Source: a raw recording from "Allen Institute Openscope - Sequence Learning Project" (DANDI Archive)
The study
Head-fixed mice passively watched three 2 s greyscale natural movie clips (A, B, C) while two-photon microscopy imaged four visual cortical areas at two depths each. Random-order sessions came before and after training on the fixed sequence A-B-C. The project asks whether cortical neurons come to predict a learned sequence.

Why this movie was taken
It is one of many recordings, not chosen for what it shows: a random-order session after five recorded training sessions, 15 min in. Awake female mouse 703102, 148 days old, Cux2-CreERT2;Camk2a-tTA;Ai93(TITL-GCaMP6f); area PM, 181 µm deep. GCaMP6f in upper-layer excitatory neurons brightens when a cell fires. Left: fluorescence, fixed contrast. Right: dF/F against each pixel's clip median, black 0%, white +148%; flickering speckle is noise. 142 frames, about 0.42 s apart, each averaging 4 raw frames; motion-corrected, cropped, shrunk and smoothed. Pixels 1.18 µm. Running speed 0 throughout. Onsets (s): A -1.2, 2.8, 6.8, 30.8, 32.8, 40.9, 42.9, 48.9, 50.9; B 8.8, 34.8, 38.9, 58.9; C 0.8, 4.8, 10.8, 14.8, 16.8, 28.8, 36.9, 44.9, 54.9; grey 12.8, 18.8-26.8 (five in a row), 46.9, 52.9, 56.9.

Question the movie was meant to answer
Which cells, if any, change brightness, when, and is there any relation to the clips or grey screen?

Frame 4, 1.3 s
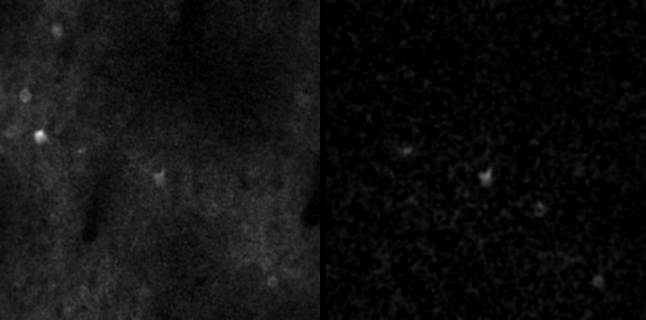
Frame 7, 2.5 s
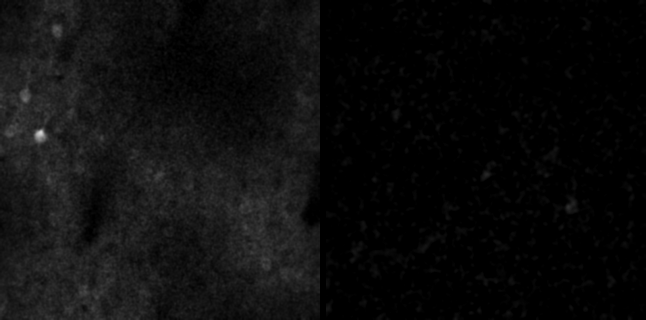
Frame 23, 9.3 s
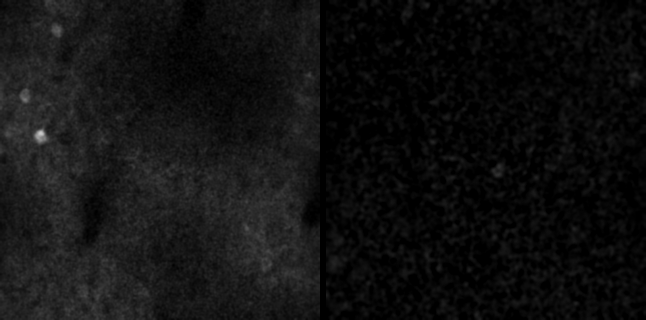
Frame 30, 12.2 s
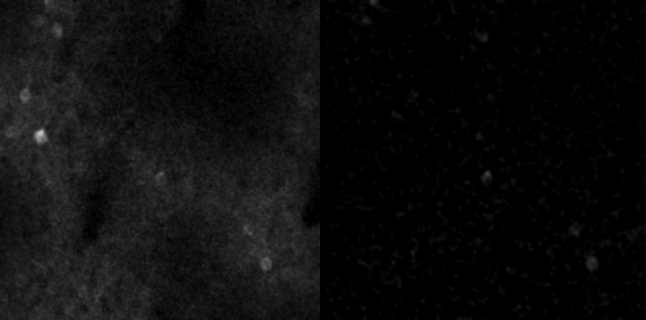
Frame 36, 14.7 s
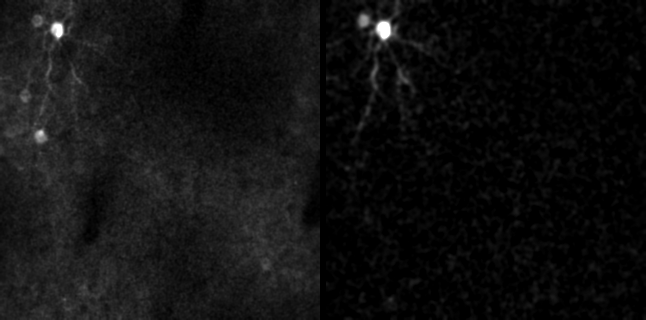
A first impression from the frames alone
Field-wide faint rise soon after B and C begin, even when the usual cell bodies stay silent. Frames: the speckle is denser at 1.3, 5.0, 15.1, 29.4, 45.4 and 55.5 s (0.2-0.6 s into C) and at 9.3, 35.3 and 59.3 s (0.4-0.5 s into B) than in most late-clip frames (2.5, 12.2, 18.5, 30.3, 38.7 s) or early A (3.4 s). Because black is 0%, more visible speckle can mean a small shift in the mean. Inference: summed activity of axons and dendrites may follow clip openings. At 45.4 s it is present while the central neuron fails, as if input arrives without recruiting that cell. It is not exclusive: 34.5 s, late in A, looks similar. Monitor light leaking into the detector or slight brain motion could also cause it. The notes treat the speckle only as noise.

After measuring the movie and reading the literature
Background brightening is mostly stray light, probably the screen
The whole picture gets slightly brighter just after clips B and C start, but blood vessels brighten too and the same pattern appears in another mouse, so most of it is probably light from the stimulus screen reaching the detector, not brain activity.

The first reader noticed that background speckle thickens just after clips B and C begin, and suggested that axons and dendrites were responding together. The brightening is real. Eight of the nine named B and C frames are among the brightest 20 of 142; 45.4 s is weak. Openings are brighter than endings in 9 of 9 C and 3 of 3 B trials, but not for A or grey (label shuffle p 0.0005). It occurs with the central neuron silent, at 5.0 and 45.4 s.

The neural reading does not hold as the main cause. Vessel interiors contain no neuropil, yet all three vessels measured brighten on every usable C and B trial. In the one least affected by the display floor, the rise equals that of the tissue around it (46 against 39 for C, 41 against 40 for B); the other two, about half clipped, mostly rise less. My earlier 'vessel' trace was mainly a dark strip around one vessel, so I use it only as a dark-region signal. Splitting each frame into a constant added everywhere and a part proportional to local fluorescence puts about 86% of the change in the constant, and injected signals confirmed that the two are separable.

The strongest test is across animals. In PM of another mouse the shift is nearly flat across the field, and clip and phase predict its dark-region signal with cross-validated R2 0.87. That waveform predicts all three recordings of this mouse at r 0.63-0.77, best at zero lag, for B and C separately. That is what stimulus light in the detector would produce. In all, 4 of 4 PM recordings from two mice show it; the LM and AM recordings do not.

The source is inferred: I had no clip luminance or line-blanking data. Several measurements go against a pure leak. A decaying response fits slightly better than an instantaneous one in the main movie and other6. The main map is stronger in bright tissue. Clip A differs between the two mice. A proportional component remains in the main movie, 3.6% for B/C over A/grey, p about 0.005, though B and C themselves rise only 1.3% and none of five other movies repeats it. A small real response mixed with leak is therefore possible; visually driven neuropil is well known in V1.

Motion does not explain it, and averaging or smoothing cannot create clip-locking. No paper from this dataset was found. Stimulus light entering two-photon detection is a known problem, and vessel interiors are a known black reference. In these PM movies, clip-locked field-wide signals need such a reference before being read as neural.

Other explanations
(a) Summed activity of axons and dendrites as the main cause: about 8%. For: neuropil is visually driven; a proportional component remains in main (B/C minus A/grey +3.6%, p 0.004-0.006) and correlates 0.46 with the fraction of active pixels; decay fits slightly better in main and other6. Against: 3 of 3 vessels rise; two mice share the waveform at zero lag; the proportional part repeats in 0 of 5 movies (p 0.81 other3, 0.83 other4, 0.51 other6, 1.00 other2, 0.97 other5). (b) Scattered or out-of-focus fluorescence carrying real activity into vessels: about 5%. For: it would make vessels rise and the main map non-flat. Against: near-flat map in other3, left vessel rising as much as its surround, shared waveform across mice. (c) Motion or focus: about 1%; shift uncorrelated with brightness, running 0; axial movement not measured directly. (d) Bleaching, display scaling, repeated frames: about 1%; the change follows clip phase, contrast is fixed, no duplicates. A mixed case, leak plus a small real neuropil response, is nested within the best explanation, at about 25%: B and C rise by only +1.3% each (2/3 and 6/9 trials); most of the contrast is A (-3.1%) and grey (-1.6%).

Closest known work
Nearest: PMC9041195 (passages read). Same: it states that stimulation light can interfere with fluorescence detection in two-photon imaging and cause light artefacts in the image. Differs: an LED controller to avoid it, not this dataset, mouse PM or movie clips. Left as new: only that this happens in these particular recordings, a technical note. PMC4299654 (passages read): per-frame black level from a region such as a vessel interior; same correction principle, no clip-locked light in the passages read. PMC5519560 (passages read): genuine visually driven neuropil responses in mouse V1, more reliable than somata; differs in area, gratings and being neural. PMC10192216 (passages read): OpenScope, same mouse line, neuropil subtraction; no leak mentioned in the passages returned. PMC8285106 (passages read): Allen LCD 15 cm from the eye; not shown to be this rig.

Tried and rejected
First additive/proportional fit stopped on an empty bin and was rerun with new masks. The automatic vessel mask proved to be mainly a dark strip, so vessel cores were measured separately. Calcium decay as a discriminator: clear only in other3, not relied on. Motion: rejected. Processing: the right panel's dF/F and black-at-0% display exaggerate small mean shifts as speckle, as the reader said, but the shift is in the left panel too; averaging 4 raw frames blurs timing to 0.42 s and cannot create clip-locking; 0.9 px smoothing can bleed tissue signal into narrow vessels only at their edges; display-floor clipping shrinks vessel changes; the 1-min excerpt leaves 3 usable B trials. Not testable here: line blanking, clip luminance, other planes. Searches found no published leak in this dataset.

